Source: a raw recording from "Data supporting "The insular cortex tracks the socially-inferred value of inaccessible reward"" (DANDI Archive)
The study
The authors image the anterior insular cortex of male mice trained to link a cue with a milkshake reward. On separate days the cue comes with the reward out of reach while three, one or no other mice can get it. Touch and pain tests follow each session. They ask how the insula represents a reward only others can reach, and whether exclusion changes responses to pain.

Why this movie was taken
It is one of many such recordings, not chosen for its content, and may be uneventful. Awake wild-type C57BL/6J male Cage20-M4, lowest social rank in its cage, is tested after a one-mouse exclusion session. A head-mounted one-photon miniscope images GCaMP7f (brighter when neurons are active) through a GRIN lens. Left: fluorescence. Right: dF/F, against each pixel's 25th percentile in the clip, -12.7% (black) to +84.3% (white). The clip, 0 to 59.7 s, starts 19.5 min into a 23 min recording; 200 frames, each averaging 3 raw frames, about 0.3 s apart. Hot water is logged at 14.9 s (approximate). Scale not recorded; the view may be rotated or mirrored. The stored movie was motion-corrected and apparently spatially filtered: dF/F is only relative, and dark halos may be artefacts. No bleaching correction was added.

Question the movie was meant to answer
Does activity in this field change around the hot-water stimulus, and if so where, when and in which direction?

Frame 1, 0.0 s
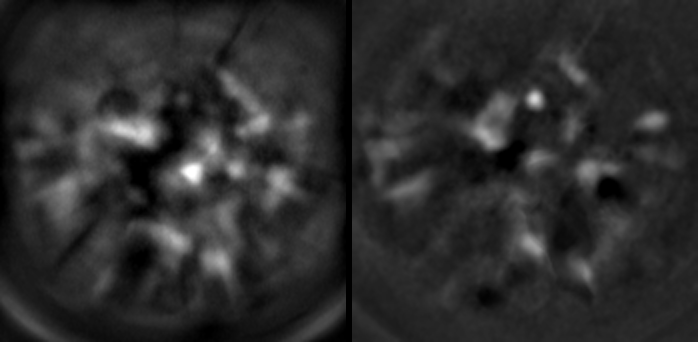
The anterior insula is active before any logged stimulus, with a scattered minority of its neurons above their own low-activity level. This cortical area combines taste, visceral, thermal and pain signals with motivational and social context, through excitatory pyramidal cells restrained by local inhibitory interneurons. When a neuron fires, calcium enters through voltage-gated channels and GCaMP7f brightens, then decays over some hundreds of milliseconds or more, so each frame reports recent spiking rather than single spikes. The background does not say which cell types carry the sensor.

The strongest relative signal comes from one compact, round source, probably a single soma, that is faint in the fluorescence view. The brightest central source there is only modestly raised in dF/F, so resting brightness, set by expression and focus, is a poor guide to activity. Broader patches probably mix several cells, dendrites and out-of-focus neuropil. Thin dark lines are probably blood vessels; dark spots beside active sources could be filtering halos rather than inhibition.

Hot water, logged near 14.9 s, should drive heat-sensitive afferents. In mice the main cortical map of skin temperature is in the posterior insula, where warm responses begin within about 0.3 s (PMC9946826). The anterior insula takes most thalamic input from associative and motor nuclei (PMC7538160), so heat signals here are probably less direct. The test is whether this mixed ongoing activity then rises, falls or changes membership, beyond its spontaneous variation.

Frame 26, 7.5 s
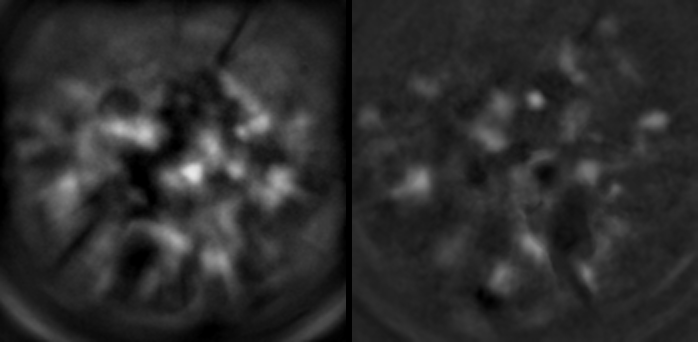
The insula reshuffles its active cells with no logged stimulus, showing how far its ongoing activity wanders on its own. Two elongated sources in the lower field brighten together, peaking near 1.4 s, then dim over the next several seconds. That fast rise and slow fall fits a brief spike burst followed by weaker firing and calcium clearance; shared input could explain the pairing, but one event cannot show it. A lateral mid-field source also switches on between about 2.4 and 4.2 s. The compact soma holds until about 4 s and then fades, while the broad patch beside it fades throughout; these declines outlast GCaMP7f decay, so firing probably tapers rather than stops. By 7.5 s a new source has lit up near the lower edge.

A dark zone beside the broad patch clears within about 3 s while the patch loses little brightness, so it was not simply that patch's halo. The brightest central source falls below its low-activity level from about 3 s. Because this dip sits on the source itself, a halo is a less obvious explanation; reduced firing is plausible, though a small focus shift could mimic it. A response to hot water must stand out from this turnover.

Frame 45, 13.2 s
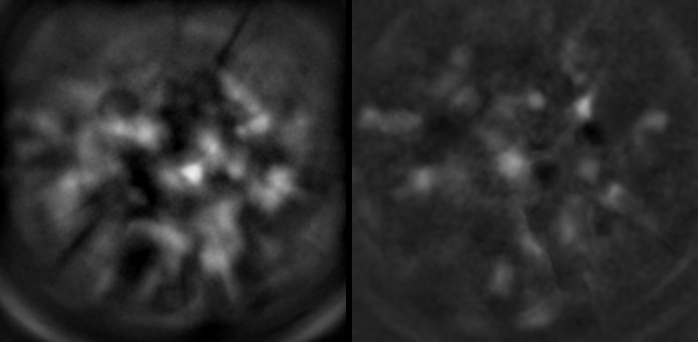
The insula first quiets in most cells that were active, then recruits a different set, still before the logged hot water. From 7.5 to 11.4 s the broad patch beside the compact soma, the soma itself and the paired elongated sources keep fading, as expected if their firing tapers, while a lateral source holds and a second lower-edge source rises to about 10.5 s. The turnover then quickens: between about 11 and 12.6 s a compact source in the upper field switches on, and a rounder one beside the central dip follows. By 13.2 s the lateral mid-field source is rising as well, and the broad depressed zone in the lower field has lifted, with part of it now mildly active.

The central source's dip deepens until about 12.3 s, then partly recovers while its neighbour brightens. A halo from that neighbour should deepen it, so the recovery favours a real change in firing or focus.

These near-coincident onsets could be spontaneous, or reflect handling or anticipation. The log is approximate, so an early heat response is not excluded, but activity is already shifting before 14.9 s.

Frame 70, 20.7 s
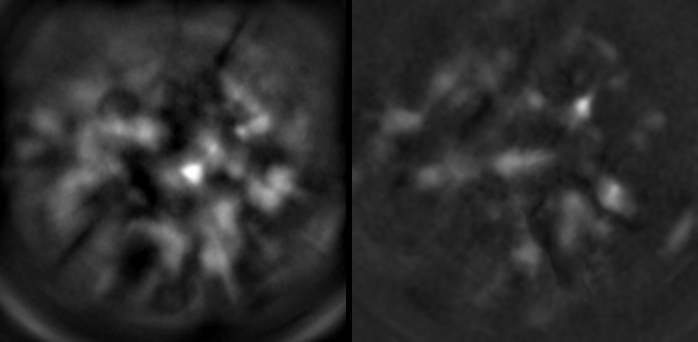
The insula's active set changes in two steps around the logged hot water. The first precedes it: the lateral mid-field source climbs mainly from 12.6 to 14.1 s, then holds. Through 16.8 s the upper compact source and the round cell near the former central dip weaken, and the spot beside the upper source stays depressed.

The second step runs from about 16.5 to 18.6 s. The lateral source rises again and the opposite lateral patch starts to brighten; about a second later the upper source brightens, its depressed spot vanishes and a separate source switches on beside the round cell. Because the spot vanishes as its neighbour brightens, a simple halo is unlikely. The round cell keeps dimming until about 19.2 s, then recovers, and the two merge into one elongated signal by 20.7 s.

Shared heat or arousal input could recruit these cells within 2 to 4 s. Vessels hardly shift, so sideways movement is a weak explanation; a focus change remains possible. Gains outnumber losses, but a similar number of sites switched on together in the opening seconds. The lower-edge sources only continue a fade begun before the log. Filtering holds the field's mean nearly constant, so a uniform surge would be hidden.

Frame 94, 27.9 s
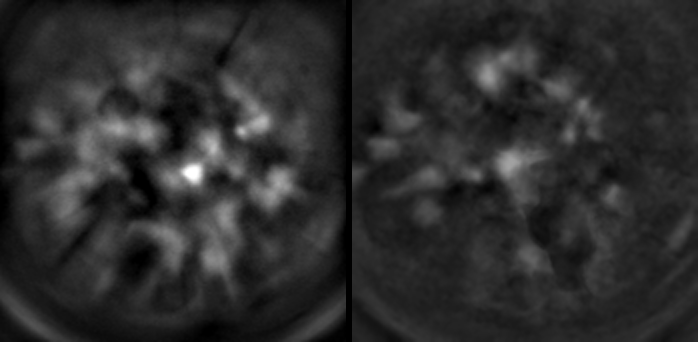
The insula keeps passing activity between local groups 6 to 13 s after the logged hot water, with gains in some cells offset by losses in others. The upper source that joined the 17 to 18 s switch tapers, but two small neighbours come up beside it by about 24 s before the trio weakens. The lateral mid-field source also fades, and the lower-field patch dims to about half, with only its lower margin dipping below its low-activity level, suggesting that the earlier recruitment is waning.

Meanwhile, new sources farther along the upper field build from about 24 s to 27.9 s, and those at the opposite lateral margin brighten. These late recruits could reflect lingering heat sensation, arousal or behaviour after the stimulus, but spontaneous turnover remains plausible.

The central elongated signal resolves into two peaks at 21.9 s, so it probably contained separate sources rather than activity spreading from one cell. Between about 22 and 24 s another source lights up in line with them, so that a row of active sites briefly crosses the mid-field. The central part then extends abruptly into a sharp-edged wedge by 24.3 s; neuropil recruitment or a focus change could do this, while the vessels barely move.

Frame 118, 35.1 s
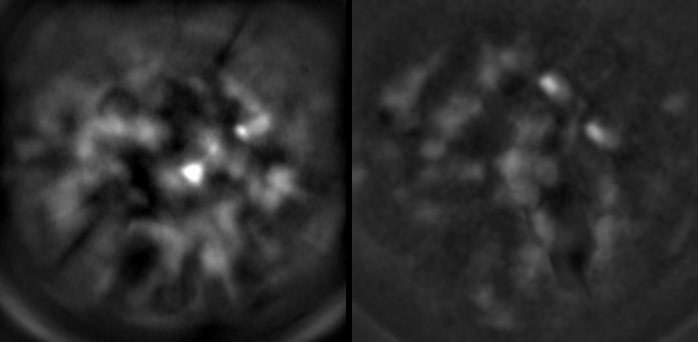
The insula moves its activity to new groups 13 to 20 s after the logged hot water, as the earlier recruits wane. The upper-field cluster and the outer sources of the opposite lateral margin fade over seconds, while a patch just inside that margin builds to about 33 s. The central elongated signal fills out by 29.1 s and then slowly weakens, consistent with sustained firing that tapers.

A compact source farther along the upper field, already rising at 27.9 s, climbs in steps and is strongest at 35.1 s. Below it, a cluster of small sources gives way between 31.5 and 33.9 s to one sharper source, already visible in raw fluorescence. Shared input could drive both, but their staggered courses argue against one common trigger. The brightest central source, which has been above its low-activity level for much of the time since 14 s, sinks near it by 31 s and rises again from about 32 s. From about 34 s a small lower-field source below it switches on.

Such delayed recruitment fits changing arousal or behaviour, or spontaneous turnover, better than a prompt heat response. The raw source above the central one narrows meanwhile, so a small focus shift may contribute. The sharp-edged boundary in the lower field persists, making neuropil recruitment a weaker explanation for the wedge.

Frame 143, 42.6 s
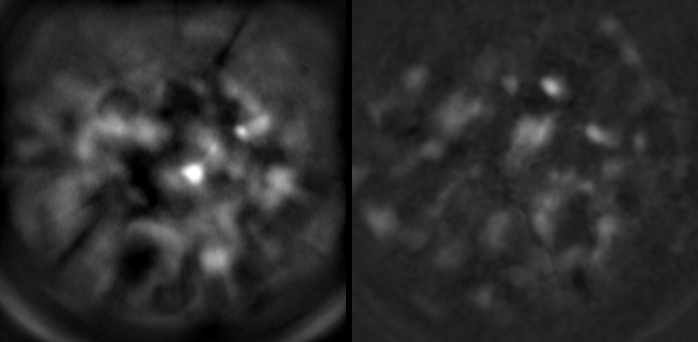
The insula holds a few cells active while their neighbours turn over, now 20 to 28 s after the logged hot water. The upper compact source keeps strengthening to about 39 s, then eases. The sharper source below it declines from about 36 s. Their diverging courses further weaken the idea of one shared drive, and the upper cell probably kept firing, since calcium clearance alone would have dimmed it.

The brightest central source sinks back toward its low-activity level, while the patch just above it builds unevenly and is strongest at 42.6 s. The opposite lateral patch rises from about 36 s to 39 s, then weakens. The small lower-field source peaks near 36 s and stays partly active.

Between 41.4 and 42.6 s, several separated sites brighten: a small cell beside the upper source, a lower lateral source and patches in the lower field. This is the broadest joint onset so far, and brief shared input, perhaps tied to behaviour, is possible. Coming about 27 s after the log, it is poor evidence for a heat response. Tissue shifts slightly near 41.8 s and the lower-field source rounds up in raw fluorescence while tissue above it dims, so movement or focus may contribute.

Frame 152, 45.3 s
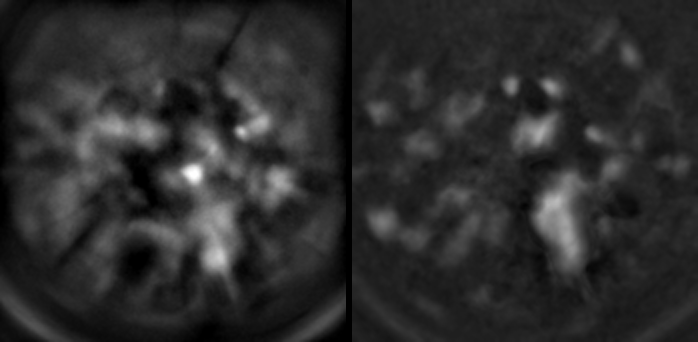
The insula now recruits a large local group, in the lower field below the brightest central source, about 28 to 30 s after the logged hot water. At 42.6 s this group is only a weak arc around a quiet centre. Its upper part rises first, a patch at its lower end follows by 43.5 s, and the space between fills by 44.4 s into one band that keeps strengthening to 45.3 s. This build-up over 2 to 3 s suggests accumulating spikes across several neurons and their neuropil, perhaps through shared input or local excitation. Raw fluorescence rises there too, while the vessel and brightest source hold their places, so bulk movement is a weak explanation; a local focus change remains possible.

Elsewhere, the small cell beside the upper source strengthens as that source eases, and the patch above the central source stays active. The area flanking the band dims, from inhibition or filtering halo. Such a late, local rise fits behaviour or spontaneous recruitment better than prompt heat.

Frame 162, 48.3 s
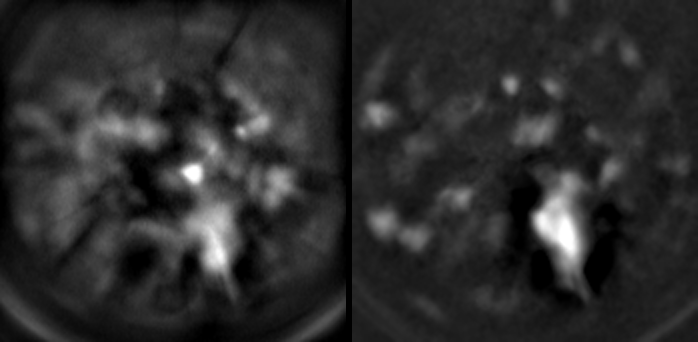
The insula's lower-field group keeps intensifying without spreading far, now 30 to 33 s after the logged hot water. From 45.3 to 48.3 s the band climbs steadily while its main outline stays nearly fixed, and its dF/F peak has shifted from the upper part to the middle and lower part by about 46 s. GCaMP7f responds faster than this, so firing is probably still increasing or drawing in more cells within the group, perhaps through recurrent excitation. The band's core reaches the top of the dF/F scale by 48 s, so its continued rise is clearest in raw fluorescence. The band is several times wider than the compact sources, which favours several cells plus neuropil over one soma. The tapering tail at its lower end also brightens, possibly from dendrites or axons.

The flanks darken on both sides in step with the band, so a filtering halo now looks likelier than inhibition. Elsewhere, the source beside the band peaks near 46 s and fades, the patch above the central source weakens, and lower lateral cells brighten. This local build-up remains poor evidence for a prompt heat response.

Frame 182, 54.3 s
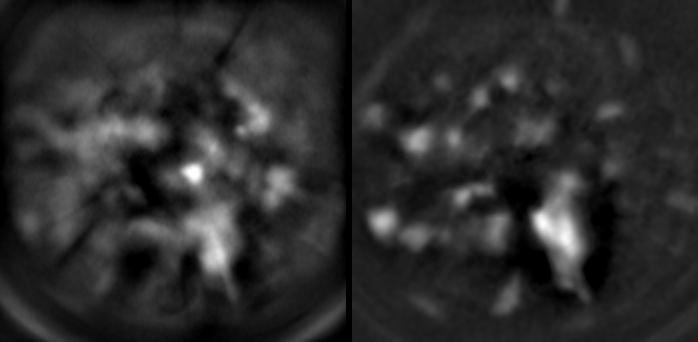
The insula's lower-field group passes its peak near 49 to 50 s and then eases slowly, while smaller groups on one side of the field switch on in sequence, 33 to 39 s after the logged hot water. The band is still the strongest signal at 54.3 s, and its slow decline suggests that firing tapers rather than stops. One flank of the band behaves differently: it dims to about 51.5 s, then brightens abruptly by 52.5 s while the middle fades in raw fluorescence, so the group probably contains cells with separate time courses.

A lateral source peaks at about 50 s and fades, then extends toward the band by 54.3 s, probably through a neighbouring cell or process. Sources beside the band and near the lower edge rise by 50.4 s and persist. A broader lateral source and a compact one across the upper field start rising between 51.3 and 51.6 s, almost together with the band's flank, and two small upper ones follow by 53.4 to 54.3 s.

Most of these onsets are staggered, which favours local turnover, but the near-coincident trio of distant sites could reflect brief shared input, perhaps tied to behaviour. The flanking tissue stays dark while the band remains bright, still consistent with a filtering halo. The delay makes a direct heat response unlikely.

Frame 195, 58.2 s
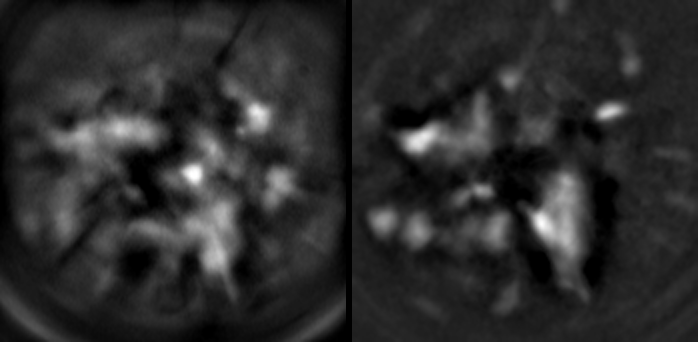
The insula hands activity from its lower-field group to new sites 39 to 43 s after the logged hot water. The band keeps fading through its middle and lower part, consistent with tapering firing and calcium clearance, but its flank source dims less and brightens again by 58.2 s, a second rise independent of the middle.

The compact upper source and the upper lateral one across the field, which began together near 51.5 s, now step up again. The compact one leads from about 54.3 s and the lateral one follows about a second later; both are high by 56.4 s and stay so. The repeated pairing makes shared input more plausible, though the lag leaves separate local drive possible. Diffuse signal builds more slowly beside the lateral source, gaining a narrow limb by 57 to 58 s, probably from neuropil or neighbouring cells. Raw fluorescence also tightens near the compact source, so a small focus shift may contribute. The dark zone above the lateral source deepens with it, favouring a halo over inhibition.

These late, mixed gains and losses resemble the pre-stimulus turnover. The 17 to 18 s switch remains the better-timed candidate heat response, though one trial cannot establish it.

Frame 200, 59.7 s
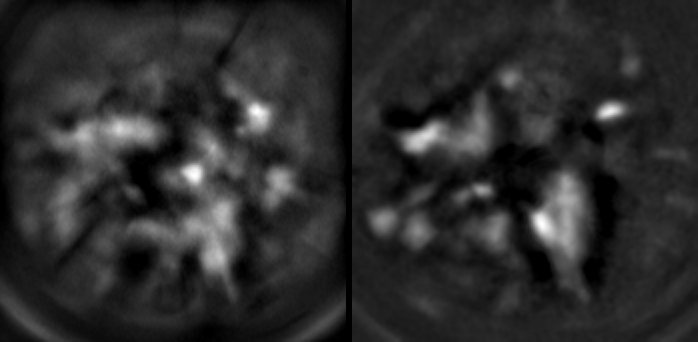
The insula mostly holds its active set through the last 1.5 s, about 43 to 45 s after the logged hot water, with a few small exchanges. The band and its flank source remain active, so these cells are probably still firing. The upper pair diverges: the compact source strengthens further while the lateral one eases, so any shared drive is not binding them now. The lower-edge patch and some small lateral sources keep dimming gradually, as expected if firing wanes and calcium clears. A faint elongated source appears above those lateral sources from about 58.8 s and strengthens to the end, probably a newly active cell or process. Diffuse signal beside the upper lateral source holds or grows, supporting a separate contribution from neighbouring cells or neuropil.

The clip ends without a return to the opening pattern. Activity changed after hot water, at first mostly as gains at scattered sites, but turnover of similar size preceded it and larger joint onsets came about 27 s later. The 17 to 18 s switch is the best-timed candidate response. Sideways movement does not readily explain it, but focus change and spontaneous activity remain alternatives, and repeated trials would be needed to separate them.

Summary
The anterior insula combines bodily signals, including heat and pain, with motivational and social state, through excitatory neurons restrained by local inhibition. GCaMP7f reports their recent spiking. Here, small groups of active cells keep replacing one another. Before the logged hot water, a compact soma and broader patches fade while other sources rise, with turnover quickening by 12 to 13 s. One lateral source rises mainly from 12.6 to 14.1 s and holds. Between about 16.5 and 18.6 s several separated sites brighten, and by 20.7 s an elongated central signal and the lateral source are prominent. Those recruits wane as new upper and lateral groups appear through 42 s. Near 42 s many sites switch on together, and from about 43 s a lower-field group builds into the strongest signal of the clip, peaking near 49 to 50 s and then tapering slowly. Two distant upper sources step up near 52 s and again at 54 to 56 s, and stay active at the end, alongside the lower group, so the field never returns to its opening pattern.

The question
Partly. Activity does change after the logged hot water. The best-timed candidate response is the switch about 2 to 4 s later, when an upper source, both lateral sides and a central source brighten: of 79 sites compared, 11 gain clearly and 2 lose. The lower-edge sources were already fading and are not part of it. However, equally many sites switched on together in the opening seconds, the pattern was changing before 14.9 s, and three other recordings, two from this mouse, show bursts of similar size away from logged stimuli. Vessels barely shift at the switch, so sideways movement is unlikely; focus change is not excluded. Spatial filtering holds the field's mean nearly constant, so a uniform rise or fall cannot be judged. The largest rise, from 42.6 s to about 49 s, starts nearly 28 s late and is poor evidence for a direct heat response. One trial cannot separate heat from arousal, behaviour or spontaneous turnover.

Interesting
First, the lower-field group fills in over seconds and is still active at 59.7 s. Its flank source rises again near 52 and 58 s while the middle fades, and ends brighter than the middle. This could be sustained firing in neighbouring cells with partly separate time courses. I am moderately sure of local activity, less so of its cause. Source extraction, focus controls and two-photon imaging could separate cells from neuropil; synchronized behaviour video could test a link to licking or grooming.

Second, distant sites switch within about a second or two of each other at 17 to 18 s, near 42 s, and near 52 s. They may share arousal or behavioural input, but my confidence is low. Test whether the same cells co-activate across trials more than in time-shuffled data, with pupil and motion recorded.

Third, the brightest central source stays bright while its dF/F changes modestly, from a pre-stimulus dip to about 19% above its low-activity level, against more than 80% for the lower group. It could be firing tonically, expressing strongly or unhealthy. I am sure of the mismatch, not the explanation. A calcium-insensitive reference fluorophore, electrophysiology and histology could distinguish these.

